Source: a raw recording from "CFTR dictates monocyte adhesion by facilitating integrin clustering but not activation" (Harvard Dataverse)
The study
The authors examine whether and how CFTR affects monocyte adhesion through integrins. Flow-chamber movies were recorded on three days, with or without the chemokine CCL2 and with 0, 10 or 50 µM CFTR inhibitor.

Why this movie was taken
It is one of many fields recorded to compare monocyte behaviour under flow between conditions. This one has no inhibitor and no CCL2 (the latter inferred from the folder label). The run is labelled '5P10I'; the paper describes a chamber coated with P-selectin and ICAM-1. The monocytes' source is not recorded for this assay; other folders use human blood monocytes. 'Adherence' names the assay, not what each cell does. Single greyscale panel, transmitted light with DIC-like relief; no fluorescence, so integrins cannot be seen. A dark band at the edge appears to be the channel wall. 30 raw frames, 0.1 s apart (inferred), 0 to 2.9 s; 512 x 512 px, about 0.97 µm per pixel (inferred). No registration or shading correction. Shear stress and time since flow began are unknown; cell density differs between fields.

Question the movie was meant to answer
Without CCL2 or inhibitor, which cells move and which stay in place under flow, and how do the moving cells travel?

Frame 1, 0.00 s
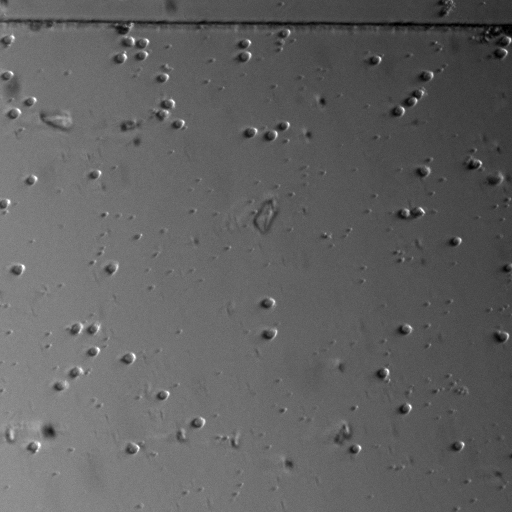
Monocytes leave flowing blood by catching on the vessel wall, and this chamber reduces that wall to two adhesion molecules, P-selectin and ICAM-1. In general, P-selectin binds PSGL-1 on the monocyte through bonds that form and break quickly, so a captured cell rolls as new bonds form at its front and old ones fail at its rear. ICAM-1 binds the β2 integrins LFA-1 and Mac-1, which hold a cell firmly only once they are activated. Chemokines such as CCL2 normally supply that signal. With neither CCL2 nor CFTR inhibitor here, the field tests baseline behaviour: how many cells let the flow carry them, roll, or stay put.

About fifty monocytes lie at or near the coated surface, mostly compact, round and roughly 12 µm across, without the flattened outline of spread cells. Many are single, but some sit in pairs or short strings, perhaps because captured cells helped catch others, though chance settling or clumping could do the same. The much smaller bodies between them are probably platelets or cell fragments. A few blurred objects lie out of the focal plane and may be in the stream or on another surface. Roundness fits rolling, recent arrest or simple settling alike, so only displacement over the next frames can separate them.

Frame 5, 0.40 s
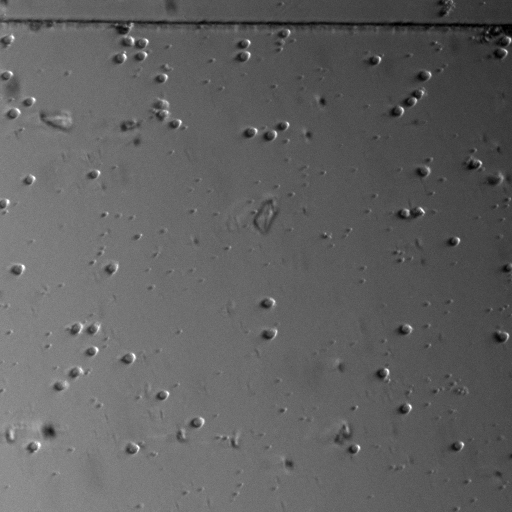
About half of the monocytes are already creeping along the coated surface while the rest hold their positions, so baseline adhesion here is mixed. The movers all travel the same way, parallel to the channel wall, which points to flow carrying them rather than crawling. Many slip less than 1 µm in 0.4 s, and the faster ones advance about 1–3 µm, or roughly 3–7 µm/s, with round outlines. Unattached cells beside the surface would normally be swept along far faster, so these are probably rolling on P-selectin bonds, although rotation itself is not resolved.

One cell in a small cluster goes furthest, about 7 µm, while the cell beside it stays put. Its outline softens as it draws past that neighbour, probably because it is being pushed up out of focus and losing some contact with the coating.

The stationary cells may be held by basally active integrins or merely paused on selectin bonds; 0.4 s is too short to tell.

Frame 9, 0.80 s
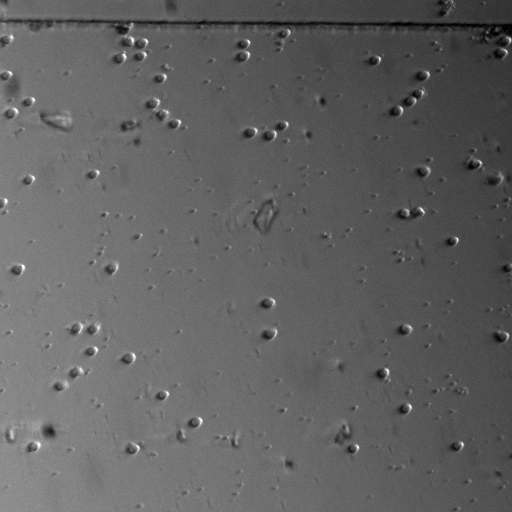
The cell that was passing its neighbour has come down on the downstream side and been caught again, showing how quickly this surface can recapture a monocyte. Its outline sharpens within 0.1 s as it jumps about 4–5 µm, then it moves roughly 2–3 µm in the next tenth and less than 1 µm in each tenth after that. The neighbour stays fixed. This return to focus supports the earlier idea that the cell had been lifted from the coating: drag probably tipped it over the obstacle, and its PSGL-1 then engaged P-selectin again. Integrin–ICAM-1 binding may help, but a slowdown this brief does not demonstrate arrest.

Elsewhere, several round monocytes continue downstream by about 1–2 µm, close to their earlier rate, and others creep less, which fits slow rolling limited by bond breakage. About half the cells, including neighbours of movers, do not shift. Cells on the same coating under the same flow therefore differ, probably in bond number or basal integrin activity, though local coating density could also vary.

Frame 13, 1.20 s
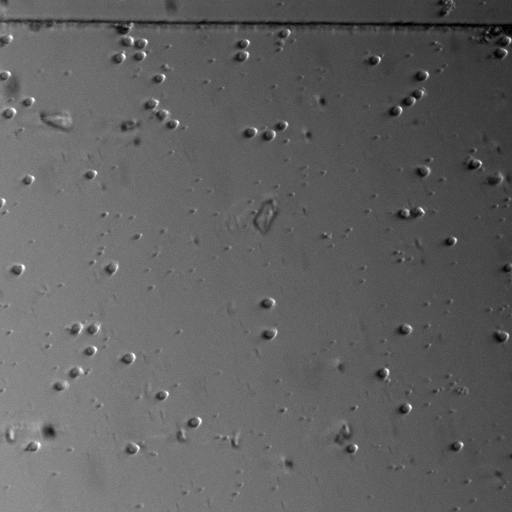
The movers are still rolling slowly, and no cell visibly detaches or hops in this interval. About ten round monocytes slip 1–2 µm downstream, or roughly 3–5 µm/s, much as before, and a similar or larger number creep by less than 1 µm. For cells this size, such speeds probably require P-selectin bonds to keep breaking and re-forming, because free cells near the wall would normally cross many micrometres in this time.

A string of three near the channel wall shows how individual the hold is. The middle monocyte stays fixed while its downstream neighbour draws away by about 1 µm and its upstream neighbour closes in by nearly 2 µm. They probably meet nearly the same flow, so the middle cell must resist drag better, perhaps through more selectin bonds or basally active β2 integrins on ICAM-1.

About half the cells remain in place, which fits firm adhesion, but prolonged selectin pauses are still possible. On one of them, far from the channel wall, a small attached body has swung around the cell's flank to its downstream side. It is probably a platelet, fragment or bleb pushed round by drag that does not shift the monocyte itself.

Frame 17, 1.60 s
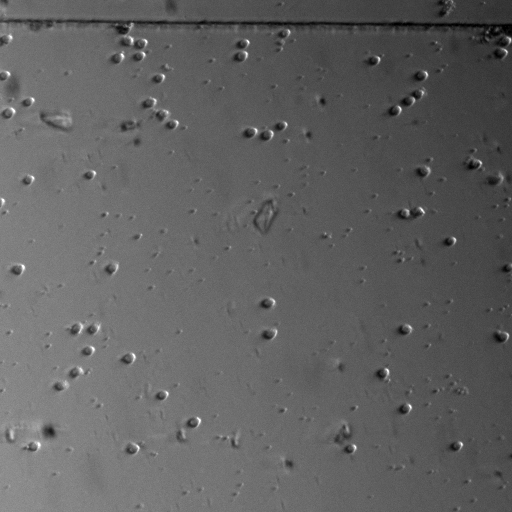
The rolling monocytes are moving unevenly, as expected if a few short-lived selectin bonds set each cell's pace. In the three-cell string described at 1.20 s, the middle monocyte still does not shift, while the leading one pulls about 2 µm further downstream and also slips roughly 1.2 µm toward the channel wall. Flow alone would give a nearly straight path, so an off-centre bond probably failed and let the cell pivot about those remaining, although flow deflected by its neighbours could contribute.

In a second trio, the middle monocyte advances about 2 µm toward a downstream neighbour that holds its place. A fixed cell can therefore become an obstacle to one rolling behind it. One cell in the loose cluster far from the wall moves about as far, while most others slip 1 µm or less.

No monocyte visibly detaches, spreads or flattens. On the fixed cell carrying a small body, that body is now drawn out beyond the downstream edge, so flow is pulling on it while the monocyte keeps its place. About half the monocytes remain fixed, now for 1.6 s, which modestly favours firm adhesion over brief selectin pauses.

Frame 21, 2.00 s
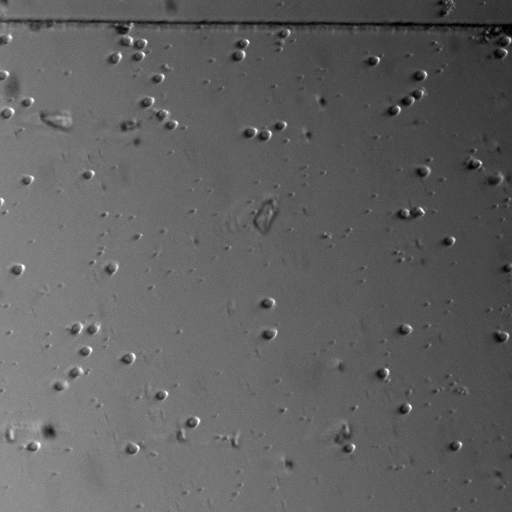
Selectin-type slow rolling continues, and no monocyte on the coating visibly detaches, although one fixed cell is losing the small body attached to it. That body, drawn downstream at 1.6 s, now sits about 10 µm from the cell's centre with a gap between them, and it softens by 2.0 s as though lifting off the surface. It is probably a platelet, fragment or bleb held by a thin tether too fine to see. The monocyte does not shift as flow pulls on it.

The faster movers advance about 2 µm in 0.4 s, or roughly 5–6 µm/s, while others slip 1 µm or less. In one pair near the channel wall, one cell moves about 2.4 µm and its partner scarcely moves, again pointing to differences in each cell's own hold. In the three-cell string, the leading monocyte goes a further 2 µm downstream and nearly 1 µm more toward the channel wall, so its sideways drift has outlasted a single step. The widening gap argues against a firm cell–cell bond joining it to its fixed neighbour. In the second trio, the middle cell has nearly reached its stationary downstream neighbour, which does not yield.

Many monocytes have now resisted drag for 2 s. That strengthens the case for firm adhesion, probably through basally active β2 integrins, though multiple selectin bonds could also hold them.

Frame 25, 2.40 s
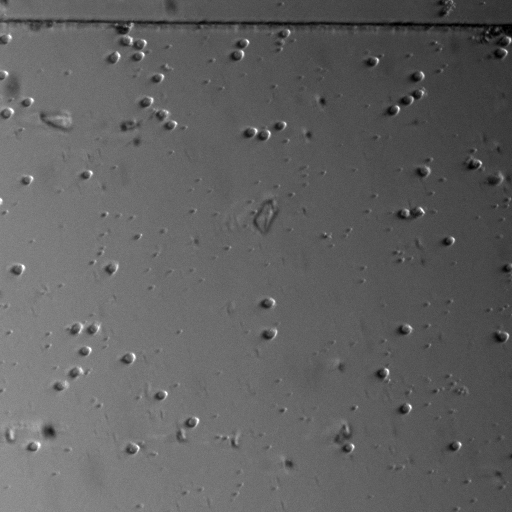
The slow rolling persists, and one monocyte begins to speed up. A single cell near the channel wall, creeping at about 2 µm/s when the interval opens, lengthens its steps and reaches roughly 10 µm/s, covering about 3 µm in all. It probably lost some of the P-selectin bonds that were setting its pace, although it is never thrown free. Another single cell farther from the wall goes about 2 µm, and most other movers slip 1 µm or less, as expected while selectin bonds are replaced nearly as fast as they fail.

In the second trio, the middle cell slows to about 2 µm/s beside its stationary downstream neighbour, after covering about 2 µm in an earlier interval of equal length. The neighbour may be blocking or sheltering it, but it crept about this slowly before it came close, so a return to its usual bond-limited pace fits equally well. Slowing beside another cell therefore need not mean its own integrins have activated. In the first string, the middle cell still holds while the cells on either side creep.

The small body drawn off a fixed cell is gone by 2.1 s, so its attachment probably failed and flow carried it away; the monocyte stayed put. No cell visibly detaches, spreads or newly arrives, and about half the population remains held without added CCL2.

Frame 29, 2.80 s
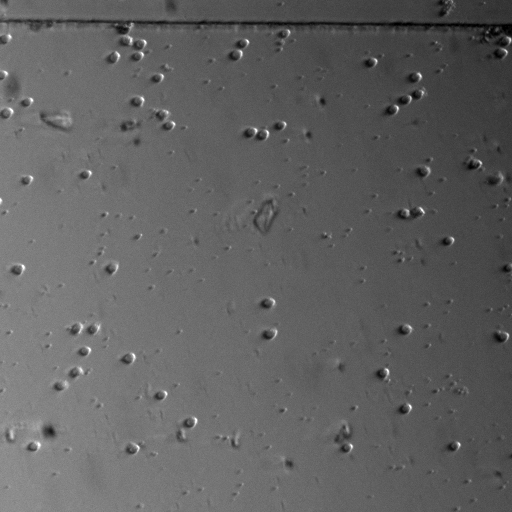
The leading monocyte of the first string briefly loses its grip and is caught again. It creeps about 1 µm, jumps roughly 6 µm downstream between 2.5 and 2.6 s, blurring as it goes, and is sharp again by 2.7 s, slipping about 1.5 µm more over the next two tenths. Probably its last few P-selectin bonds failed together, drag carried it at about 60 µm/s averaged over that tenth, and new PSGL-1 contacts then braked it. In other work, neutrophils rolling on P-selectin make a forward microjump each time a load-bearing membrane tether breaks (PMC4928115). Unlike the earlier hop, no neighbour lay visibly in its path, so an obstacle is not needed. The blur could be fast movement, slight lift, or both.

The fixed middle cell does not follow, which supports there being no firm cell–cell bond. The upstream cell closes in by about 1.5 µm. In the second trio, the middle cell picks up again to about 1.5 µm in 0.4 s while its outline touches the stationary neighbour, so that neighbour is not stopping it.

Other movers keep to 1–3 µm or less; the monocyte that sped up earlier holds about 7 µm/s. About half the monocytes have now held for 2.8 s, consistent with basal firm adhesion but not proof of integrin activation.

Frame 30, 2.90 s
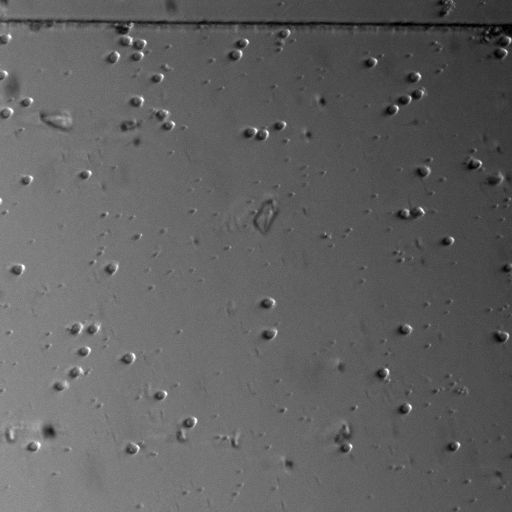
The population stays divided between held and slowly moving monocytes to the end, and this last tenth of a second brings only small steps. The clearest mover, a round cell passing a short string of neighbours, advances about 0.8 µm with a sharp outline. It has kept nearly this pace, 7–8 µm/s, since about 2.5 s, so it is rolling steadily on a weaker hold, as would follow if fewer P-selectin bonds were sharing the load, rather than making a single slip. A few others move about a third to half a micrometre, near the limit of what can be measured, and no cell repeats the large hop. In the second trio, the middle cell creeps about 0.3 µm against its fixed downstream neighbour.

Over 2.9 s without added CCL2, about half the monocytes held, while the other half travelled downstream by slow, uneven rolling with rare slips and recapture. Basal β2-integrin binding to ICAM-1 probably holds many of the fixed cells, but their round shape and this short record cannot rule out multiple selectin bonds.

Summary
P-selectin captures flowing monocytes through quick-breaking bonds with PSGL-1, so held cells can roll; ICAM-1 can fix them firmly if their β2 integrins are active. Between 0.00 s and 2.90 s, 29 of about 55 monocytes moved by more than 1 µm; nearly all the others stayed within about 0.3 µm.

Most movers went 1–12 µm, averaging about 1–4 µm/s, all downstream and with compact outlines, as expected for slow rolling. One monocyte covered about 30 µm. It passed its fixed neighbour between 0.1 and 0.7 s, rolled slowly until 2.5 s, then slipped about 6 µm in a tenth of a second and was recaptured by 2.7 s. Another sped up from about 2.1 s and kept near 7–8 µm/s. In the second trio, the middle cell closed on a stationary neighbour and kept creeping beside it. One fixed cell lost a small attached body to the flow by 2.1 s without shifting. The fixed half showed no visible spreading. Probably some have basally active integrins, though multiple selectin bonds could also hold them. In neutrophils, P-selectin engagement alone can activate β2 integrins near the bound PSGL-1 within a second, and β2 integrins also support slow rolling (PMC9692129), so both groups here might use them without chemokine.

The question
The movie answers this partly. It clearly separates cells that move from those that stay: about half creep downstream and half do not. Their manner of travel is also fairly clear: slow, uneven translation along the surface, with rare slips and recapture (0.2–0.6 s and 2.5–2.6 s). In an earlier recording of this same field, one cell near the channel wall came free and was swept off at roughly 560 µm/s, so the movers here are strongly held back. Rolling is the best reading, although rotation is unresolved. About twenty of the fixed cells lay at the same spots in that earlier recording. From the distance the movers travelled between the two, the gap is probably 10–20 s, which favours firm adhesion over brief selectin pauses. What holds them remains unanswered, since integrins are unseen. One field without CCL2 also cannot show an effect of CCL2 or CFTR.

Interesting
1. Movers cluster near the channel wall: about four-fifths of cells there moved, against about a third farther away. Shear is generally lower beside a side wall, so weaker holding, perhaps from uneven coating, is plausible. A second untreated field shows the same tendency, but in a third most cells far from the wall also moved, so the pattern is not general and its cause is unsure. Map mobility across replicate fields with labelled P-selectin and ICAM-1.

2. Both large hops belonged to the same monocyte. It may carry less PSGL-1, or the surface along its path may be sparsely coated. Confidence is low, with one cell, although two other untreated fields also hold one or a few cells that outrun the rest. Track cells for minutes, stain PSGL-1 afterwards, and see whether different cells slip at the same sites.

3. Some of the best-held monocytes, including the middle cell of the first string, have rough outlines, possibly from attached platelets or fragments. In other work, activated platelets bind monocytes through P-selectin and PSGL-1, strengthened by contacts such as platelet GPIb with Mac-1 (PMC10225702), so attached platelets might influence the monocyte's hold. Confidence is low: smooth cells also stay fixed, and one fixed cell lost its attached body and still held. Label platelets with CD41, remove them, and compare retention with and without β2-integrin blockade.

